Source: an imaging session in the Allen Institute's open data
# In deep visual cortex, the stimulus picks the cells and arousal sets their gain

A running mouse watches stripes that fill a screen. The screen goes grey for three seconds, and the stripes return confined to a small patch. The mouse keeps running, and the part of the scene that one piece of its visual cortex looks at is much as before. Yet about half a millimetre below the brain's surface, most of the excitatory cells that were busy fall nearly silent and their neighbours take over. Forty minutes later the full-screen stripes come back, and so do the first cells.

In this hour from one mouse, each kind of stimulus had its own crew of strongly active cells. Arousal changed their output twofold or more while largely keeping the same cells in the lead, and a minute of adaptation narrowed activity towards the crew. About one cell in eight had slow signals and little regard for which picture was on the screen.

## The circuit and the experiment

The cells lay at nominal depths of 434 to 514 micrometres in primary visual cortex, most likely in layer 5. From other work, the pyramidal cells of this layer collect input from the layers above, from the thalamus and from other cortical areas. They send the result to other parts of the cortex, the striatum and the brainstem.

The mouse, a four-month-old male in the Allen Institute's V1 Deep Dive project, made the calcium indicator GCaMP6s in its excitatory neurons. Six planes were imaged six times a second. Many cells appeared in several planes, and 1,088 outlines came down to 524 cells, each counted once here. Activity is given as percent fluorescence above baseline, with the glow of the surrounding axons and dendrites (the neuropil) removed, or as firing inferred from the fluorescence.

The head-fixed mouse had no task. In blocks of a few minutes it saw drifting gratings, either full-screen or in a patch over most cells' receptive fields, as well as sparse light and dark spots, photographs flashed three a second, a 30-second film and five minutes of grey. Responses began within one imaging frame of the stimulus. Judged by inferred firing, the film reliably drove 79% of the cells. Photographs were told apart by 72%, full gratings by 44% and patch gratings by 25%, and spots revealed a receptive field in 26%.

This mouse ran for 39% of the hour, averaging 34 cm/s, including virtually all of both full-grating blocks. It also sat nearly still for some 25 minutes, including the grey period, and appeared to grow drowsy. Every kind of stimulus could therefore be compared during running, and several were also seen at rest.

## 1. Each kind of stimulus has its own crew

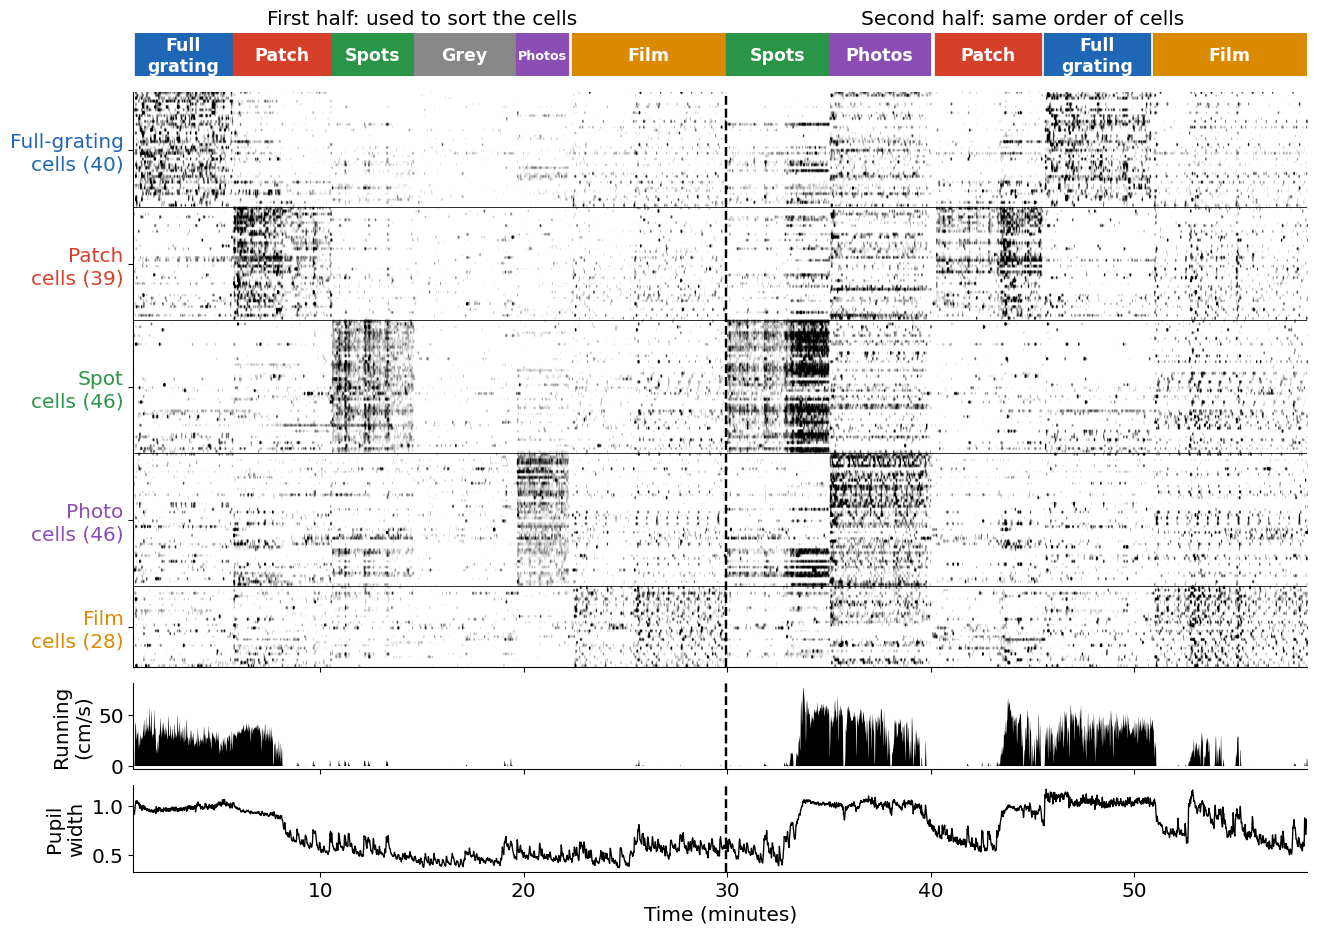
Each row above is a cell, darker when active. The 199 cells shown are grouped by the stimulus that drove them best in the first half hour. In the second half hour, with the stimuli in a different order and a larger set of photographs, 71% favoured the same kind again, against 20% by chance. Counting all cells, weak ones included, 58% did.

The crews were small. During gratings or spots, the most active 75 cells, a seventh of the population, carried about 60% of the evoked activity. Two blocks of the same grating shared 51 to 53 of those 75. Full gratings, patches and spots shared only 12 to 19 with one another, little more than the 11 expected from independent draws. Photographs and film spread activity more widely and borrowed from the other crews.

The crews were intermingled. A cell's nearest neighbour belonged to its crew no more often than chance. Nor were they closed classes: 79% of all cells responded selectively, if often weakly, to at least two kinds of stimulus. What changed was which cells responded strongly.

Other Allen recordings have shown that the kind of stimulus can be read from visual cortex activity (Esfahany and colleagues, 2018). The near-chance overlap here suggests a simple cause. Each cell may need its own combination of size, motion and timing to cross a high threshold, so that meeting one stimulus's requirements says little about meeting another's. Rivalry between crews is not needed to explain it.

## 2. Enlarging a grating changes which cells answer

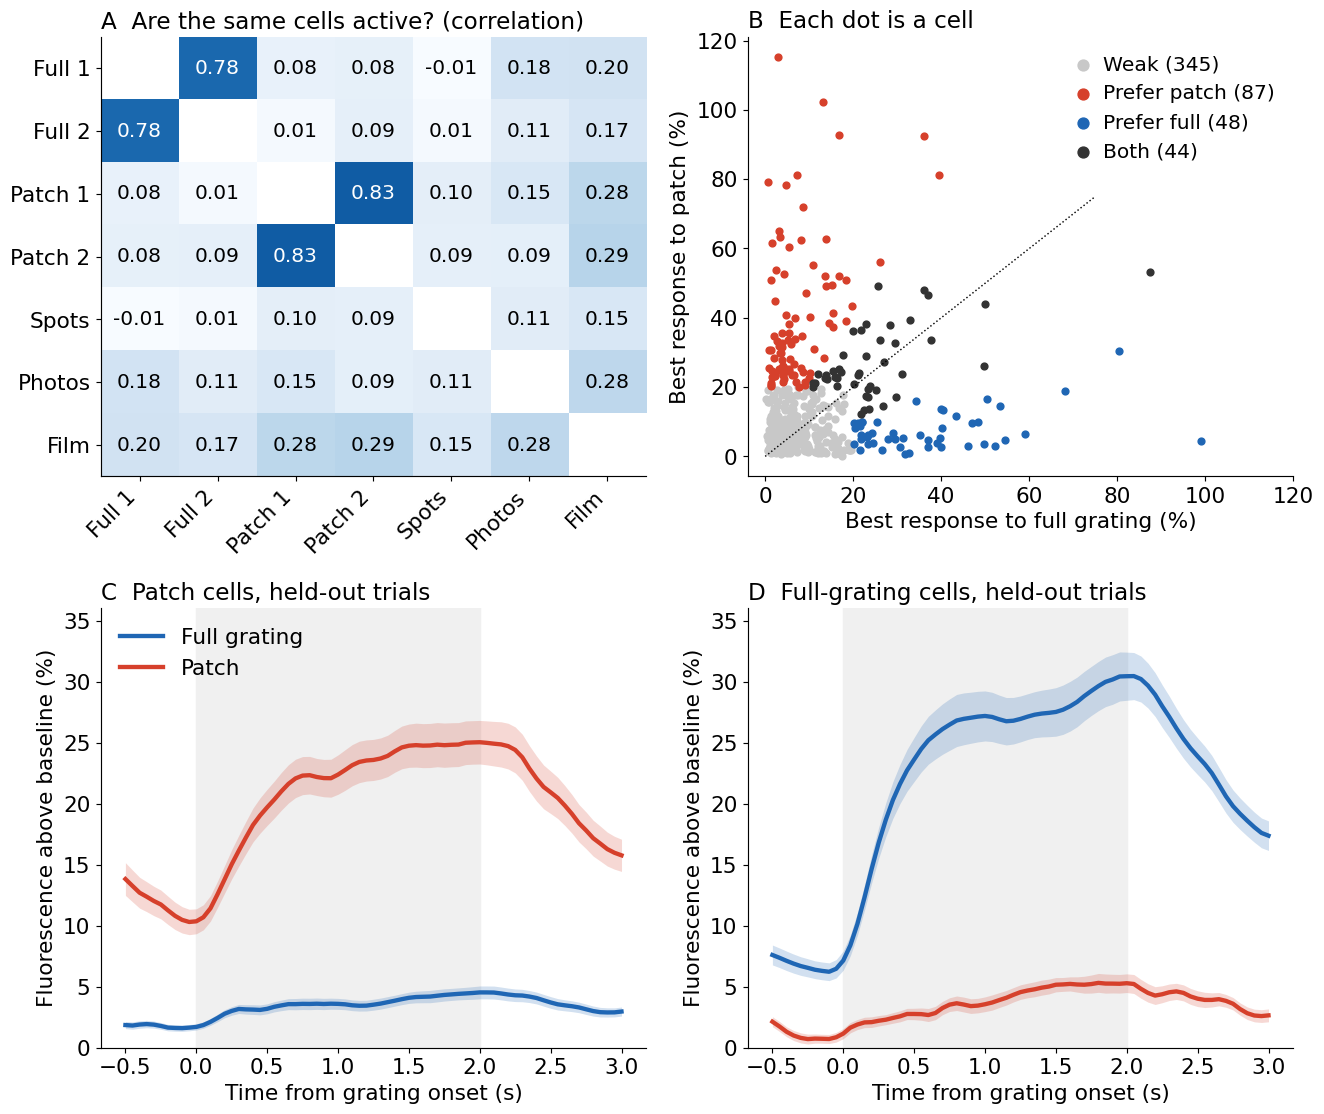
The sharpest case is the pair of gratings, which differed only in extent. Panel A compares the cells' mean activity between blocks, during running only. The pattern across cells correlated at 0.78 between the two full-grating blocks and at 0.83 between the two patch blocks. Between patch and full grating it correlated at 0.01 to 0.09, or up to about 0.2 for inferred firing. Running speed averaged 32 cm/s for both, and the split held at matched eye positions.

Of 179 cells whose best grating response exceeded 20%, 87 preferred the patch at least twofold, 48 preferred the full grating at least twofold, and only 44 lay between (panel B). The preference held in trials not used to classify the cells (panels C and D, where the raised starting levels are left over from earlier trials). Patch cells reached 23% with the patch and 4% with the full grating. Full-grating cells reached 27% with the full grating and 4% with the patch.

The patch drew 1.6 times as much firing from the population, but the full grating produced the clearer message. From equal numbers of trials, the population revealed which of six orientations was showing 90% of the time for full gratings and 59% for patches. Full-grating cells were also more sharply tuned, at 0.62 against 0.37 on a scale where 1 means a single orientation. Some of the code was shared: of 80 cells tuned at both sizes, 62 kept their preferred orientation to within 30 degrees.

The silencing of patch cells is most likely surround suppression. In the upper layers, somatostatin interneurons pool excitation across a wide area and inhibit pyramidal cells as a stimulus grows (Adesnik and colleagues, 2012). These deep cells may inherit that suppression or have a local version. Running is known to weaken it (Ayaz and colleagues, 2013), yet here it remained strong in a fast-running animal.

The full-grating cells are harder to explain. Some may simply look outside the patch. But of the 14 with a measurable receptive field, 9 were centred within about 15 degrees of the patch's centre, much like patch cells (13 of 20). Those cells may need input summed over a wide area, perhaps through horizontal connections.

## 3. Running multiplies what the stimulus supplies

Running raised the population's fluorescence above its grey-screen level 2.6 to 3.5 times, and inferred firing about twofold, in both patch blocks and during spots, photographs and film. Running came before rest in one patch block and after it in the other, so fatigue does not explain the effect. It also held away from rapid eye movements, and when the eyelids, which often drooped at rest, were open.

The extra activity went mostly to cells that were already driven. During spots, the cells that favoured spots rose from 13% to 27% when the mouse ran. During the patch, the same cells rose only from 0.4% to 1.2%. A cell's increase with running was similar in the two patch blocks (correlation 0.61) but poorly predicted its increase under a different stimulus (0.15 to 0.33). A list of "running cells" would thus depend largely on what was on the screen.

The gain was not uniform. Patch cells, nearly idle during spots at rest, rose from 1.5% to 7% with running, so weak inputs could be unmasked. And of 94 cells active during spots at rest, 56 more than doubled their activity in the one long run during spots, while 21 lost more than half. The boosted cells mostly had receptive fields. The suppressed ones almost never did, and about two-thirds were the slow cells described below.

In the upper layers, too, the effect of running depends on visual input, and several kinds of interneuron take part (Pakan and colleagues, 2016). The likely mechanism here is a rise in excitability that produces spikes mainly where visual input has already brought a cell near threshold.

## 4. Drowsiness more than halves the response

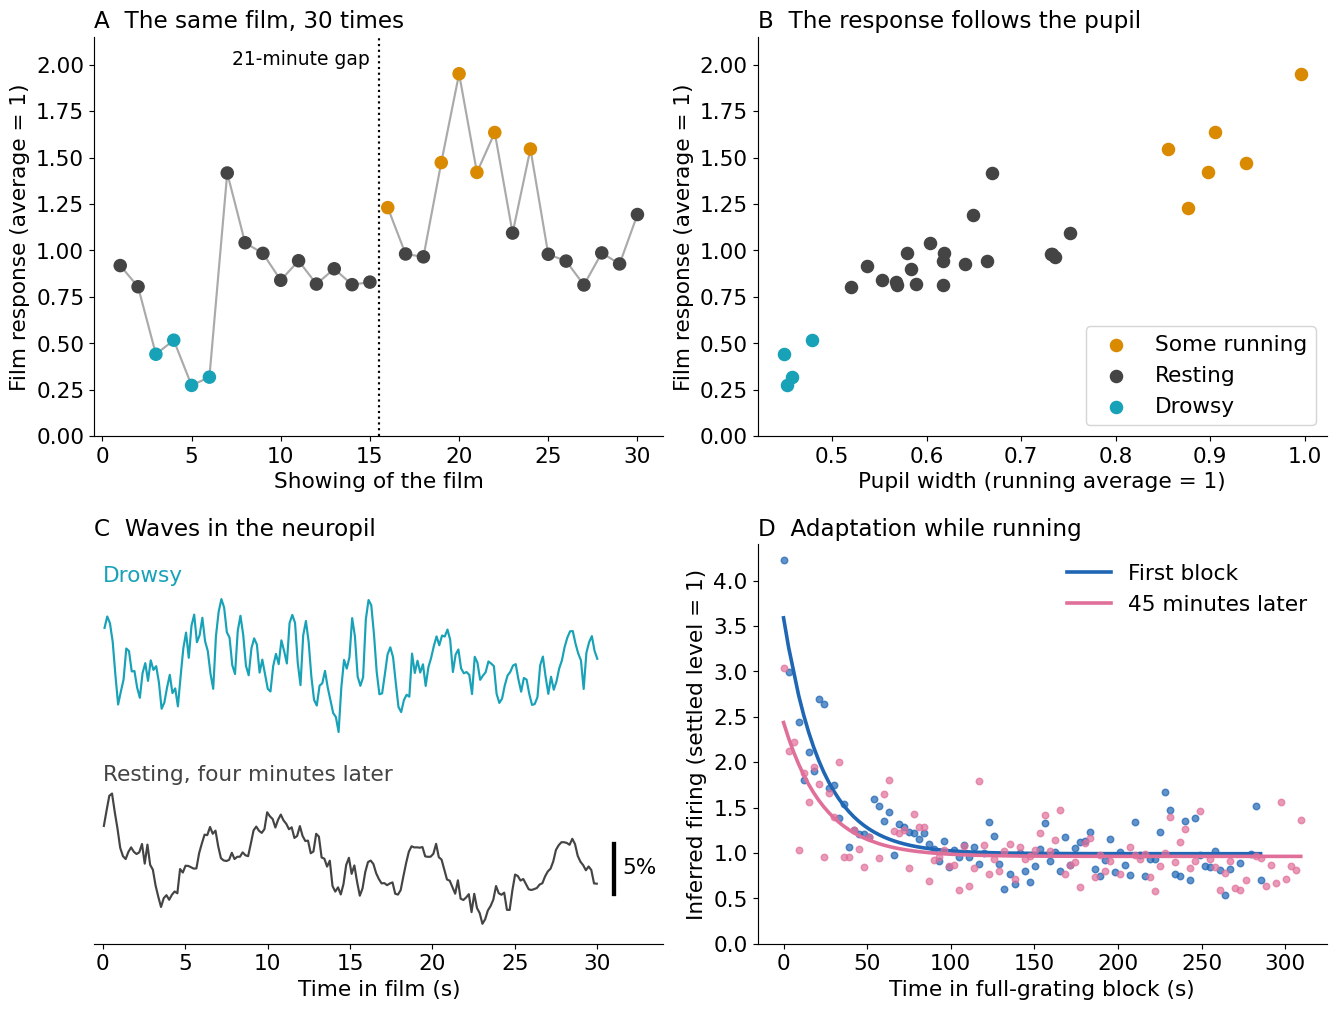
The film ran 30 times, and the response it evoked varied sevenfold (panel A). Taking the average as 1, the response was 1.54 in showings with some running (1.8 during the running itself) and 0.96 at ordinary rest. For four consecutive showings, with the mouse still and its pupil under half its running width, it sank to 0.39. Then the pupil widened, the mouse took a few steps, and the response jumped from 0.32 to 1.42 in a single showing. What had looked like habituation to a repeated film was undone at once.

Response size followed pupil width with a correlation of 0.90 (panel B). This was 0.78 among the 24 showings without sustained running, and 0.5 at ordinary rest alone. In the drowsy showings, the population identified which second of the film was playing 44% of the time, where chance is 3%. In the resting showings after the arousal it managed 78%, and with running 86%. Most of the improvement came between drowsiness and quiet wakefulness.

As the film's hold weakened, the neuropil broke into irregular waves at roughly one a second (panel C). Fluctuations in that range, unrelated to the film, doubled in size. Similar waves appeared on the grey screen, where they grew as the pupil shrank (rank correlation −0.87).

A smaller pupil admits less light, which could contribute. But from the first two showings to the drowsy four, pupil area fell by only a quarter while the response more than halved, with gaze and eyelid opening almost unchanged. Pupil size is known to track the activity of noradrenaline and acetylcholine fibres in cortex (Reimer and colleagues, 2016). Their withdrawal may have let the circuit slip into a slow rhythm of its own that competed with the eye's input. Drowsiness is an inference from one episode, since no brain potentials were recorded.

## 5. Adaptation takes a minute, favours the crew and resets when the stimulus changes

Within a two-second grating of either size, inferred firing fell to roughly half its opening burst. A slower decline ran across trials (panel D above). In the first 30 seconds of the two full-grating blocks, firing was 2.5 and 1.8 times its settled level, and it decayed with time constants of 23 and 24 seconds. The second block began just as the mouse resumed running. In the first, however, speed and pupil area were within about 3% of their later values, so visible arousal does not account for the decline.

This adaptation spread across orientations. The opening grating of each block drew 3.4 times the settled response for its orientation. The last orientation to make its first appearance drew only 1.7 to 1.9 times, although the cells had met only the other orientations in that block.

It did not fall on all cells alike. The 75 leading full-grating cells declined from about 14% to 9% above their grey-screen fluorescence, while the remainder dropped on average from 2.4% to 0.2%. Fresh gratings thus stirred many cells, and mainly their own crew kept answering.

A change in the kind of stimulus brought the surge back. At two switches in the middle of a long run, firing in the first ten seconds was about 2.2 times its later level. One of these was the switch from full grating to patch, after five minutes of the same stripes. Little accumulated over the hour: the settled response to full gratings differed by under 3% between blocks 45 minutes apart.

In layer 2/3, adaptation over seconds is shaped by parvalbumin and somatostatin interneurons (Heintz and colleagues, 2022). A guess for this slower form is that it builds up in a pathway shared by all orientations, dropping weakly driven cells below threshold, and that a new kind of stimulus escapes it by using fresh inputs. A brief neuromodulatory response to change is also possible. In its favour, the start of a running bout could produce a similar overshoot with no change of stimulus, and switches made at rest gave smaller surges of 1.2 to 1.7 times.

## 6. The cells that ignore the pictures are mostly slow cells

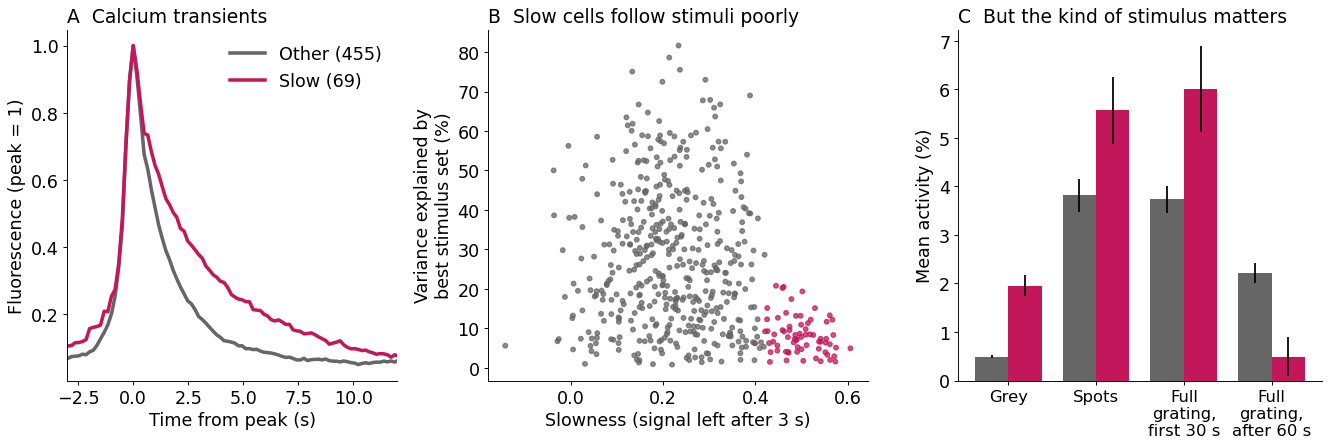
Only 36 cells (7%) showed no selective response to anything, and most lay at the slow end of a continuous range of signal speeds. In the slowest 69 cells, calcium transients took a median of 1.8 seconds to fall by half, against 1.0 second in the rest (panel A). These slow cells made up 13% of the population but 24 of the 36 unselective cells, including nearly all whose signals were strong and clean.

The other slow cells were selective, but weakly. Even the best stimulus set explained a median of only 7% of a slow cell's response variance, against 25% in other cells (panel B). Fewer than one in ten had a receptive field. They were far from silent, however. On the grey screen, 59% produced at least one large transient, against 15% of other cells.

They also registered the kind of stimulus (panel C). Their activity averaged 5.6% during spots, although they hardly cared where the spots fell. It reached 6.0% in the first half-minute of full gratings, then fell to 0.5%, a little below its grey-screen mean, while their inferred firing dropped about threefold. This happened in both blocks. The other cells, held up by the full-grating crew, declined only from 3.7% to 2.2%.

Slow cells were brighter than others and somewhat smaller in outline, and many looked filled where other cells looked like rings. That invites a dull explanation: too much indicator can slow a cell's signal and disturb its responses. Brightness alone was not enough, since 43 bright cells with faster signals were well driven. The alternative is a distinct kind of layer 5 neuron, spontaneously active and quietened by prolonged full-screen gratings, though not by the film. This session cannot decide between the two.

## 7. Cell bodies share little of their moment-to-moment variation

The drowsy waves were almost identical on opposite sides of the imaged field (correlation 0.96), but the cell bodies added little shared activity of their own. On the grey screen, pairs of cells correlated at 0.16 with most of the neuropil glow left in, and at only 0.012 with it removed. The true figure may lie between, because removing the glow also removes any firing that exactly follows it.

The remainder had some structure. On the grey screen, cells that favoured the same kind of stimulus correlated at 0.021, against 0.013 for cells of different crews, a small difference but beyond chance. During full gratings, cells with the same preferred orientation shared more of their trial-to-trial variation (0.036) than cells with perpendicular preferences (0.005), though much of that gap could reflect swings in gain, such as adaptation, common to whichever cells were being driven.

Similar cells may therefore share some inputs or connections. But the crews barely existed as groups when the drowsy mouse faced a blank screen, so they seem to be assembled mainly by their visual input.

## What this suggests about the circuit

In this one mouse, the identity of the active deep cells said a great deal about what kind of scene was present, and it stayed stable across the hour. The amount of activity was far more ambiguous. It could double because the mouse ran, because it roused, or because the scene had just changed. If this holds in other animals, the targets of layer 5 could learn what is in view from which axons fire, and how alert the animal is or how new the scene is from how hard they fire. Whether the different crews send their axons to different places remains unknown.

